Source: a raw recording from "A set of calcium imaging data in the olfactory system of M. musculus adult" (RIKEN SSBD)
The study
In vivo two-photon GCaMP imaging of the adult mouse olfactory system, from sensory neurons to mitral/tufted (M/T) cells, comparing activity during nasal airflow (natural breathing, artificial sniffing or continuous flow) and during odors at several dilutions.

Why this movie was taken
It is one of a series pairing odors (benzaldehyde, valeraldehyde) with periodic or continuous airflow; this one is benzaldehyde 1:100 with periodic airflow, one artificial sniff per 0.6 s (odor, dilution and airflow inferred from file labels). The structures are inferred to be M/T cell dendrites in glomeruli; the GCaMP variant is not recorded. Both panels show the same 509 x 24 µm strip (0.66 µm per pixel). Top, gray: fluorescence, lightly smoothed. Bottom: dF/F against the mean of 47-52 s, blurred 4 µm: black no change, red +30%, yellow +80%, white +150% or more, blue -25%, cyan -50%. 207 frames, 0.106 s apart, each the mean of 3 scans, cover 47.0-68.8 s of a 76 s recording. Odor onset, about 54 s, is inferred; offset is unknown. No motion or bleaching correction; detector offset not subtracted.

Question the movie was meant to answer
Does M/T cell calcium signal change during the odor under periodic airflow, and if so where, when and in which direction?

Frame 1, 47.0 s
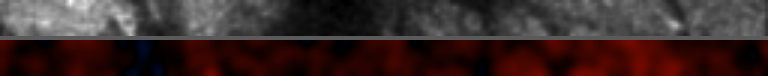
The strip crosses the olfactory bulb's input layer, where mitral/tufted (M/T) cells probably spread their dendritic tufts inside glomeruli. In the mouse, sensory axons carrying one odorant receptor converge on a glomerulus and release glutamate onto these tufts, while periglomerular and other interneurons inhibit both sides of the synapse. The tufts' calcium, read by GCaMP, therefore reflects excitation minus inhibition. Other work holds that airflow alone can drive sensory neurons, partly through their mechanosensitivity [PMC7378796], so each 0.6 s sniff may already impose a rhythm on M/T cells. Benzaldehyde will test whether odor input adds to that activity, suppresses it, or does both in different glomeruli.

Here, about 7 s before the inferred odor onset, the M/T cells are in their airflow-only state. Finely textured neuropil forms several patches, consistent with neighbouring glomeruli, separated by a dim gap that may be a vessel or sparsely labelled tissue. Calcium sits about 5% above the pre-odor mean across much of the strip, nearer +10% (at most about +15%) in the dimmer neuropil beyond the gap, and near or just below it in a few spots. This broad, modest elevation could be a sniff-driven peak or slow baseline fluctuation; one frame cannot separate these.

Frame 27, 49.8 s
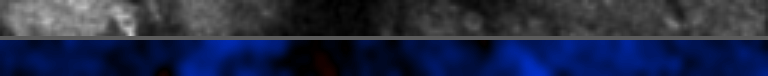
The M/T cells' calcium is rising and falling with a rhythm that fits the artificial sniffs, before any odor arrives. The modest elevation at 47.0 s becomes a deficit of about 10% within 0.4 s (deepest spots near −17%), and calcium then cycles every 0.6 s, peaking near 47.7, 48.3, 48.9 and 49.5 s and falling between, down to another low at 49.8 s. The initial elevation was therefore part of a sniff cycle rather than slow drift. Matching trials with continuous airflow lack this rhythm before odor, as expected if the puffs cause it.

Each puff probably drives airflow-sensitive sensory neurons to release glutamate onto the tufts, and calcium then falls through clearance, perhaps helped by inhibition. The glomeruli beat nearly together: the neuropil just before the far end is ahead by only about 0.03 s, which is why it is already above the mean at 49.3 s while tissue flanking the gap is still below. The swing differs between patches, about ±12% in one small domain beyond the gap and ±7% in the first patch, which a uniform change in brightness would not produce. In-plane tissue movement stays within about 0.4 µm and is a poor explanation, though movement in depth cannot be excluded.

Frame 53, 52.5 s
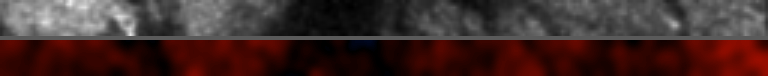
The M/T cells are still following the airflow, with no sign yet of a sustained rise or suppression before the inferred odor onset. From the deficit at 49.8 s, calcium peaks at 50.1 s and 50.7 s, is mixed at 51.1 s, falls to about 5-10% below the mean at 51.6 s (about −15% in the small domain beyond the gap) and peaks again by 52.5 s. The mean stays flat, and peaks and troughs keep the 0.6 s cycle seen before, strengthening the sniff-locked reading.

The neuropil before the far end is already above the mean at 51.1 s while the nearer patches are mixed, as at 49.3 s. The lead repeats but amounts to only about 0.03 s, so differences in sensory latency or local inhibition between glomeruli are small under airflow alone. Amplitude varies more: the small domain nearly misses its peak at 51.2 s, reaching about +3% instead of its usual +10% or so, and the far end is strongest at 52.5 s (+14%) but not at 50.7 s. An odor effect must therefore exceed this swing or shift its mean or timing.

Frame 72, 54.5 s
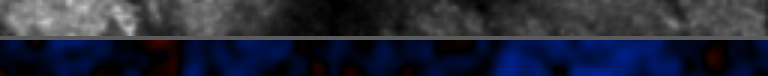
The M/T cells remain entrained to the sniffs, and around the inferred odor onset they show no clear benzaldehyde response. Calcium drops from the 52.5 s peak to about 5-15% below the mean by 52.8 s, recovers by 53.1 s, then falls at 53.9-54.0 s, rises at 54.2-54.3 s and falls again by 54.5 s. The latest peak and trough stay within the earlier airflow range, so the odor may not yet have reached the epithelium, or sensory drive may still be too weak to outweigh the rhythm.

A small rounded domain beyond the gap swings hardest: it is among the lowest at 52.8 s (about −14%), and at 53.6 s reaches about +14%, with spots near +20%, while most neuropil sits near the mean. It is then only slightly ahead of its neighbours, which peak within the next 0.1 s. This fits a single glomerulus with stronger airflow drive, beating in step with the rest. A thin strip beside the first patch barely swings at all. That opposes uniform dimming, but its location at an edge also fits sparse labelling or slight sniff-locked movement.

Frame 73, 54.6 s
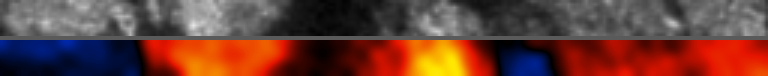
Several glomeruli have abruptly escaped the airflow range, the first likely benzaldehyde response and a fit to the inferred onset. Within about 0.1 s, M/T calcium goes from near or below the mean to about +65% (up to +80%) in a compact patch beyond the gap, about +40% in the second patch before it, roughly +30% at the far end and +20% in the neuropil before it. Under airflow alone this moment would be a trough, so the odor-driven rise is both larger and evident earlier in the cycle than the usual one; a steeper rise alone could explain the earliness.

Such speed suggests a synchronous volley of glutamate from sensory neurons, probably on the first sniff carrying enough odor, that outpaces local inhibition. The first patch and the small domain next to the strongest responder, which had swung hardest with the airflow, stay about 5-15% low. Their sharp borders with excited neighbours fit glomerulus-specific receptor input and argue against movement or global brightening. Their deficit is still within the usual trough, so they may be unresponsive, late or inhibited; the next cycles should tell.

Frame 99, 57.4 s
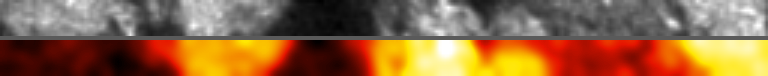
Benzaldehyde now drives a strong, glomerulus-specific M/T response that keeps the sniff rhythm. The first odor sniff recruits nearly everything: by 54.8-54.9 s the strongest patch, the far end and the neuropil between them reach about +140% or more and the second patch about +80%. The strongest patch then repeats +140% on every sniff, with troughs of about +45-60%. Repeated volleys probably arrive before calcium clears, though slow GCaMP decay would also fill in the troughs.

Glomerular time courses differ. The small domain, low at 54.6 s, reaches +85% at 55.0 s, about 0.15-0.2 s after its neighbour, and stays late on each following sniff although it beat in step with it before odor. The neuropil before the far end collapses from +140% to peaks of only +33-38% from the second sniff on. Rapid adaptation of sensory input or recruited inhibition could explain this; other work finds glutamate input that adapts within a few sniffs in some glomeruli [PMC8059884]. The first patch also responds, weakly and late: it peaks at +21% at 55.0 s, three times its airflow peak, then at +14% and +11%, approaching its airflow range by 57.4 s. A thin strip beside it rises to nearly +30% and declines slowly with little sniff rhythm.

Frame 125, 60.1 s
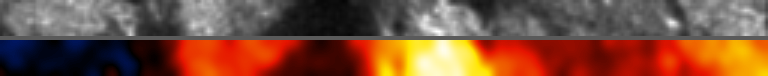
The benzaldehyde response has settled into a sniff-locked pattern in which different glomeruli fire at different phases. Part of the apparent weakening from 57.4 to 60.1 s is therefore a change in cycle phase. The strongest patch still peaks near +140% on every sniff but drops to about +50% at 58.7 s, late in the cycle. The small domain beside it peaks about 0.17 s later, and at 58.7 s it matches that neighbour. Before odor the two beat together, so this lag accompanies benzaldehyde. Later or weaker sensory input, or early inhibition recruited by the odor, could produce it. The first patch, now back to swings of about −5% to +7%, also runs about 0.13 s later than it did under airflow alone, so the odor still shapes its timing.

Peak by peak, adaptation is glomerulus-specific: the second patch falls from about +65% at 57.3 s to +50% at 59.7 s, the far end from +120% to about +95% and the small domain from about +67% to +60%, while the strongest patch holds. The neuropil before the far end gives a steady +30% on each sniff and returns to about baseline between, above its pre-odor troughs of about −10%, so a reduced but regular excitation remains there. The first patch shows no odor suppression.

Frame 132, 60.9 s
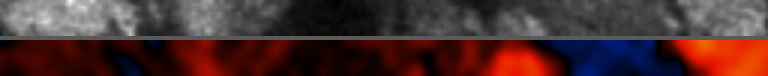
The strongest glomeruli have lost their benzaldehyde drive, probably because the odor ended, although the record gives no offset. The strongest patch gives its tenth and last large peak at 60.2 s, then falls to about +50% by 60.5 s and to near baseline by 60.9 s, a cycle phase that reached about +140% one sniff earlier. The second patch falls too, to about +10%. Airflow seems to continue, since the first patch still moves between about 0 and +6%, and its peak at 60.9 s is back on the airflow-only schedule. A missing odor-driven glutamate volley therefore fits better than a stopped sniff, though fast-recruited inhibition could contribute. The decay is fast enough to explain the earlier raised troughs as incomplete calcium clearance between sniffs.

Recovery differs by glomerulus. The late small domain still climbs to about +60% at 60.4 s, with its hottest part near +75%, before declining to about +27%, and the far end holds near +35-40%, perhaps from residual odor or slow clearance. The neuropil beside it peaks at +30% at 60.2 s but is about 5% below baseline by 60.9 s, when airflow alone would have lifted it to about +9%, suggesting after-inhibition or adapted input.

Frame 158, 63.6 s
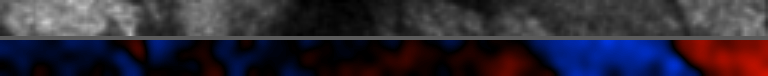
The M/T cells have returned to an airflow-dominated state, but glomeruli recover from benzaldehyde differently. The strongest patch sinks to about 7% below its pre-odor mean at 61.2 and 61.8 s, while its airflow peaks grow sniff by sniff: about +6% at 61.5 s, +17% at 62.1 s and +26% at 62.7 and 63.2 s, before it falls to near baseline by 63.6 s. The first of these resembles its pre-odor peaks of about +8%; the last are three times larger. Each sniff therefore comes to drive it more strongly, perhaps through rebound from adaptation or inhibition, or residual odor released by each puff.

The late small domain declines from about +27% to near baseline by 62.9 s, but in steps: it humps at about 61.7, 62.5 and 63.1 s, each time as its neighbour bottoms out, so a small late input remains. The neuropil before the far end swings only between about −14% and −5% at first, and its peaks climb to about −1%. Its troughs are slightly deeper and its peaks about 10% lower than before odor, so its airflow response is reduced, not silenced. The far end stays about +10-35% with sniff modulation, suggesting lingering odor input or slow calcium clearance there.

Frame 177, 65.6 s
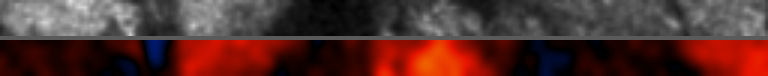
After benzaldehyde, the M/T cells still follow the airflow, but the strongest patch now answers each sniff more strongly than before the odor. It returns to near baseline at the troughs (63.6, 64.1, 64.8 and 65.3 s), yet its peaks reach about +30% at 63.8 s and +33-36% from 64.5 s, with hottest spots near +45%, against about +8% before odor. Its swing has roughly doubled. Calcium that simply had not cleared would raise the troughs and fade, so renewed input each sniff is likelier. Recovery from adaptation or inhibition, with some rebound, could produce it; odor lingering in the nose remains possible. The second patch peaks higher too, at +17-20%, but its floor has risen and its swing is no larger than before odor, so it has not gained airflow response in the same sense.

The small domain peaks at about +10% at 64.1, 64.7 and 65.3 s, each time as its neighbour falls, and is near baseline in between. It therefore beats about half a cycle late and at less than half its pre-odor swing, although it was in step before benzaldehyde.

In the neuropil before the far end, peaks reach about baseline while troughs stay near −13%, so its airflow response remains smaller and lower than before odor. The far end swings between about +25% and +10%, its troughs a little lower than at 63 s, suggesting slow recovery.

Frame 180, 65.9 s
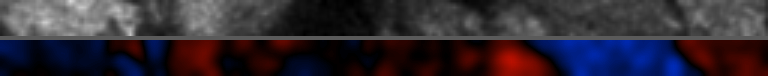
The M/T cells are finishing another sniff cycle, and the glomeruli wind down in sequence rather than together. Calcium in the strongest patch falls steadily from about +36% to near baseline in 0.3 s, so it can clear within half a sniff. That supports renewed input as the source of each post-odor peak. Withdrawal of glutamate probably sets this fall, perhaps hastened by local inhibition.

The small domain beside it rises from about +3% to +15% over the same interval, with its hottest part near +25%, matching its late rises at 64.1, 64.7 and 65.3 s. Opposite changes across this border oppose a global brightness change and fit separate inputs or inhibition.

The neuropil before the far end dips first, by 65.7 s, and settles near −12%, no deeper than its recent troughs; the first patch drops below baseline only by 65.9 s. The far end eases to about +7%, so its recovery from the odor probably continues.

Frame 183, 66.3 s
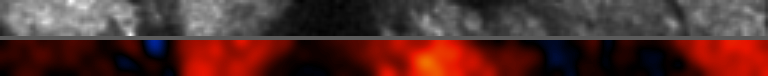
The next sniff drives another wave of calcium through the M/T cells, largest again in the strongest patch. It climbs from near baseline at 65.9 s to about +11% by 66.0 s and +34% by 66.3 s, with hottest spots near +50%. The neuropil before the far end rises at least as early, having covered a third of its climb by 66.0 s, so the strongest patch leads in size rather than in time. The second patch follows to about +20% and the first patch mostly waits until after 66.0 s. Small differences in sensory latency probably set this order, which spans less than 0.1 s. The strongest patch's peak matches the previous sniff's, so the post-odor growth seems to have levelled off, well above its pre-odor +8%.

The small domain does the opposite, falling from about +14% to +7-9% as its neighbour surges. Delayed sensory input explains this simply; inhibition recruited by the neighbour is possible.

The neuropil before the far end rises from about −12% to +2%, which rules out silencing, but it stays short of its pre-odor peak of about +9%. The far end rebounds to about +25%, so last cycle's low value was partly a sniff trough, and its recovery remains incomplete.

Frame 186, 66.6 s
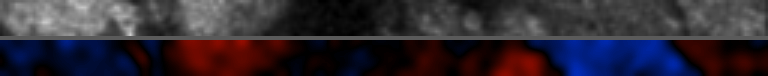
The M/T cells are leaving the sniff peak, each glomerulus on its own schedule. Calcium in the strongest patch falls by half or more every 0.1 s, from about +34% to +3% by 66.6 s. This fits a brief glutamate volley followed by rapid clearance, perhaps with inhibition. The second patch instead peaks one frame later, about +24% at 66.4 s, and is still near +10% at the end. It peaks only slightly later, so its raised floor probably reflects tonic input or slower clearance more than a longer volley.

The small domain again rises as its neighbour falls, to about +15% at 66.4-66.5 s, one sniff after 65.9 s, so its late phase keeps recurring. The neuropil beside it drops to about −12% over the same interval. Lateral inhibition could link the two, but separate sniff phases suffice, and this trough is close to the pre-odor one. The far end falls to about +4%, slightly below its last trough, consistent with continuing recovery.

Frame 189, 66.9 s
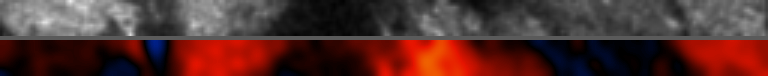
The next airflow-driven wave is rising through the M/T cells, probably as sensory neurons release a fresh volley of glutamate. The strongest patch climbs from about +3% to +15%, +31% and finally +36% by 66.9 s, equal to its previous peaks. This again supports post-odor sniff responses that have levelled off rather than kept growing. The far end and the neuropil before it begin recovering in the same 0.1 s, so the strongest patch's response is the largest but not the earliest. Only the first patch clearly lags, crossing baseline around 66.8 s.

The second patch refills from about +10% to +21%. The small domain stays near +6-10% while its neighbour surges, its low point again falling when the others rise. The neuropil before the far end recovers from about −12% to baseline, still below its pre-odor peaks. The far end returns to about +22%, just under its last peak, so its recovery is slow from one sniff to the next.

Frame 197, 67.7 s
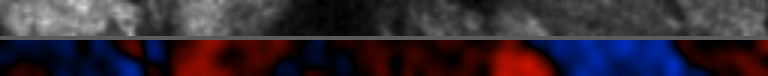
The M/T cells go through another full sniff cycle and begin a second decline, with no sign of renewed benzaldehyde drive. The strongest patch falls from about +36% to +7% by 67.1 s, returns to +35% at 67.4 s and drops to about +4% by 67.7 s. Its steady peaks fit a similar volley of sensory glutamate on each sniff, cleared before the next.

The small domain peaks at about +18% at 67.2 and 67.7 s, both times as its neighbour bottoms out. Its late phase has recurred on sniff after sniff since the odor faded, so it is persistent; but it is not a fixed property of that glomerulus, which peaked with its neighbours before benzaldehyde. Its mean is also creeping up, from about +2-5% at 63-65 s to about +15%, and the second patch's floor is rising with it, a slow after-effect rather than a sniff response.

The neuropil before the far end swings from about −12% to +2%, so its after-suppression has eased but its peaks remain below the pre-odor level. The far end peaks at only about +17% and sinks to +5%, so its recovery probably continues.

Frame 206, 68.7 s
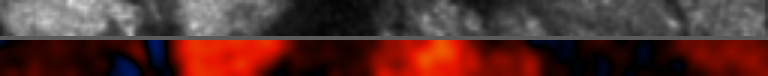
The M/T cells complete another sniff cycle and reach the next peak, still driven by airflow with no return of the benzaldehyde response. The strongest patch rises to about +31% at 68.1 s, falls to +4% by 68.4 s, then regains about +33% by 68.7 s. The far end reaches +21% and then only +15%, while the second patch climbs to about +28%, its highest since the odor faded. These small, independent changes between sniffs fit fluctuating glomerular input or local inhibition rather than a change in overall airflow strength. The far end's larger peak also means its low values at 67.7 s were partly sniff variation.

The small domain peaks at about +20% at 67.8 and 68.4 s, again late. The neuropil beside it swings between −11% and just above baseline, below its pre-odor peaks.

Overall, benzaldehyde strongly raised sniff-locked M/T calcium in selected glomeruli for ten sniffs, about 6 s, and weakly and late in the first patch. It left a roughly doubled airflow response in the strongest patch, but smaller ones elsewhere. No patch fell below its pre-odor range during the odor.

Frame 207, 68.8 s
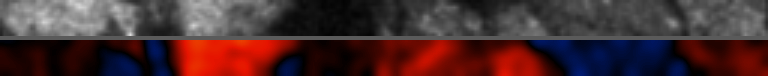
The M/T cells are leaving one more airflow-driven peak, with the glomeruli again falling out of step. Calcium in the strongest patch drops from about +33% to +17% in 0.1 s, the same rapid halving seen after earlier sniffs, as glutamate release probably ends and calcium is cleared. Its side facing the small domain falls furthest, to about +10%, while that domain rises from about +13% to +18%. Its late phase therefore repeats, probably through delayed input.

The neuropil beyond the small domain falls from near baseline to about −6%, halfway to its usual trough, so this is not evidence of new odor suppression. The second patch's core holds near +30%, fitting prolonged input, slower clearance or its slowly rising floor, although its margin by the gap dips just below baseline; that tissue is dim, so slight movement could contribute. The far end eases from about +14% to +9%.

The movie thus ends with airflow responses intact and differently timed across glomeruli, well below the benzaldehyde peaks.

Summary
Odorant-receptor-specific sensory axons excite M/T cell tufts in glomeruli, while interneurons limit that drive, so GCaMP reports the balance. From 47 to 54.5 s, calcium rose and fell by about ±7-13% every 0.6 s, all patches within about 0.05 s of each other, probably through airflow-sensitive sensory neurons; matching continuous-airflow trials lack this rhythm. At 54.6 s, within about 0.1 s, the strongest patch beyond the gap jumped to about +65% and the second patch to +40%, as a likely benzaldehyde volley arrived. By 54.9 s the strongest patch, the far end and the neuropil before it reached about +140% or more. A small domain beside the strongest patch joined 0.15-0.2 s later, and the first patch followed weakly (+21% at 55.0 s). Over ten sniffs the strongest patch held its peaks, the second patch and far end lost about 40%, and the neuropil fell to +30-38% from the second sniff. After 60.2 s the drive ended, probably with the odor. The strongest patch then built up airflow peaks of about +35%, against +8% before odor, while the neuropil stayed below its earlier level. Airflow rhythms continued to 68.8 s.

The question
Yes: M/T calcium changes during the inferred odor period, and the change is an increase. It begins at 54.6 s and lasts about 6 s in the second patch, strongest patch, small domain and far end; the neuropil before the far end responds hugely to the first sniff and then about a quarter as much. The first patch shows a weak, late increase over the first sniffs and then a beat about 0.13 s later than under airflow alone. Sniff modulation persists on a raised level. No patch is suppressed during odor; the neuropil drops below its pre-odor level afterwards. A second benzaldehyde trial with periodic airflow gives the same pattern. Limits remain: odor timing is inferred, the odor may itself be pulsed (a 0.6 s rhythm appears during odor even under continuous airflow), and the detector offset makes percentages too small, more so in dim patches.

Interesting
1. The small domain beats in step with its strongest neighbour before odor, about 0.17 s late during it and nearly half a cycle late afterwards, with its swing reduced from about ±12% to ±4%. The lag during odor recurs in the other benzaldehyde trials, while with valeraldehyde this domain stays in step, so it is not a fixed property. Delayed sensory input, or early inhibition that removes the airflow peak, could cause it. I am confident of the pattern, not the mechanism. Imaging sensory terminals and M/T tufts together would help; elsewhere, M/T timing and suppression largely followed glutamate input [PMC8059884].

2. After odor, the airflow swing in the strongest patch roughly doubles, while every other patch swings less than before; the second patch peaks higher only because its floor rises. The periodic repeat agrees, and under continuous airflow the same patch simply returns to baseline, so the gain needs the puffs. Rebound, facilitation or lingering odor carried by each puff could explain it. Odor measurements in the nose and odor-free trials would separate these.

3. The neuropil before the far end falls from +140% to under +40% in one sniff, then after odor peaks near baseline instead of +9% until the movie ends, with troughs only slightly deeper than before. The periodic repeat agrees. Adaptation of sensory input or recruited inhibition is possible. Sensory-terminal imaging and local GABA-receptor blockade could distinguish them.

